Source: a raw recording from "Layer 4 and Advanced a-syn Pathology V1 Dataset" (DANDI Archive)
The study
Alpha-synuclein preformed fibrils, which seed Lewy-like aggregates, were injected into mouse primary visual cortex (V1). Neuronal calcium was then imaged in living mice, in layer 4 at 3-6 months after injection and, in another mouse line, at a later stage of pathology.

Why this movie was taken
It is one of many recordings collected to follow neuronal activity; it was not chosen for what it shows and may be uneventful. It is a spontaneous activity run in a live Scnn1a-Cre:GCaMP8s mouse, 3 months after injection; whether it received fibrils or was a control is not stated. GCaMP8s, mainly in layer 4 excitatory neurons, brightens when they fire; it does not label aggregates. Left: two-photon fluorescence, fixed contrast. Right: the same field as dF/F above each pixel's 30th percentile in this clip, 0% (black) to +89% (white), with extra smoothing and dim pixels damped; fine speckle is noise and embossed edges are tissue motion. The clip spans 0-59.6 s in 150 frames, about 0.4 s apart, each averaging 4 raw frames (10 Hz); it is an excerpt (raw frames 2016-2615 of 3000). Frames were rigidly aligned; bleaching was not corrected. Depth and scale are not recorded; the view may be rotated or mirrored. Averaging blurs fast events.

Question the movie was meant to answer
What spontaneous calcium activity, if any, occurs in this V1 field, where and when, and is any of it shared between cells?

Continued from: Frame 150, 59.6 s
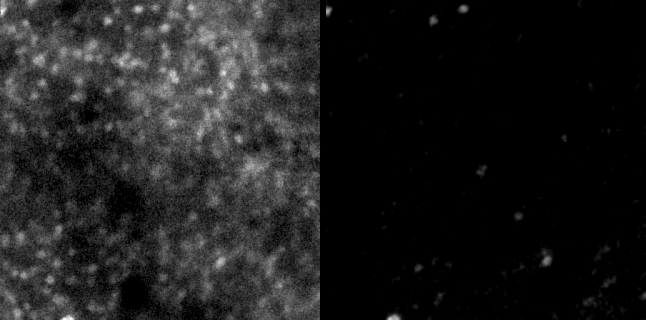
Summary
Excitatory neurons, mostly layer 4, receive thalamic and cortical input and excite one another. Their spikes admit calcium, which GCaMP8s reports until it is cleared. In this field, sparse firing moved between neurons while diffuse signal, probably from axons, dendrites and out-of-focus cells, rose and fell irregularly. It was raised from the start to a peak at 1.6 s, then at 3.6, 14.0-16.4 and 17.2 s, and usually collapsed within about a second. Local groups in the dense patch and near the void stayed active for seconds between 4.8 and 12.0 s, suggesting repeated spiking. Lulls at 22.4, 27.2 and 33.6-34.0 s left only a few active cells. Shared drive returned briefly at 26.4 and 31.2 s, built up at 35.2-37.2 s, paused, returned at 38.4 s, and recurred at 44.4, 46.8, 48.0-49.6, 50.8 and 52.4-54.4 s, recruiting cells in staggered sets. By 59.6 s most of the population was near its floor, with a few cells still raised. The floor did not fall progressively over the minute, so bleaching does not explain the late quiet.

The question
Largely answered. Sparse spontaneous activity is clear: isolated somata rise well above their surroundings at 0.0, 14.0, 39.2 and 59.6 s, and cells throughout the field take part, with repeated clustering in the dense patch. Some activity is shared. More cells started in one 0.4 s step than independent firing would give at 14.4, 17.2, 46.8 and 54.0 s, and these cells were widely separated; the smaller joint start at 12.8 s could be chance. Most of the diffuse rise is probably real neuropil calcium: the brightest fifth of frames has a background 28% higher than the dimmest fifth, but inactive somata stand out only 4% more, whereas a brightness change would scale both. Movement or defocus may contribute near 1.2-1.6 and 16.8 s. How much comes from out-of-focus cells, spike timing, cause and fibril effects cannot be determined.

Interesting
1. The patch pair was active together at 39.2 and 46.8 s, with both cells fading from 47.6 s, although one fired much more than the other between 6 and 13 s. They may share input or excite each other. Confidence is low to moderate for co-activity, since their correlation over the minute (0.46) only matches the upper limit of time-shifted traces, and low for connection. The same test over all 3000 frames would check the first; paired recordings or single-cell optogenetic stimulation would check the second.

2. Some cells outlasted the shared signal: the void-side soma through 37.6-39.2 s, an edge cell from 22.4 to 26.0 s and others through 56.8-59.6 s. Sustained spiking, slow calcium clearance or altered calcium handling could explain this. Confidence is moderate that the persistence is cellular and low on cause. Simultaneous cell-attached recording would separate spiking from clearance.

3. Diffuse signal recovered from a brief gap within one 0.4 s step at 17.2, 38.4 and 50.8 s, perhaps as short pauses in cortical drive. Confidence is moderate for the last two, where inactive somata barely changed in contrast, and lower for the first, where they changed with the background. Local field potential, pupil and running records, plus a calcium-insensitive red reference or multiplane imaging, would separate brain state from movement.

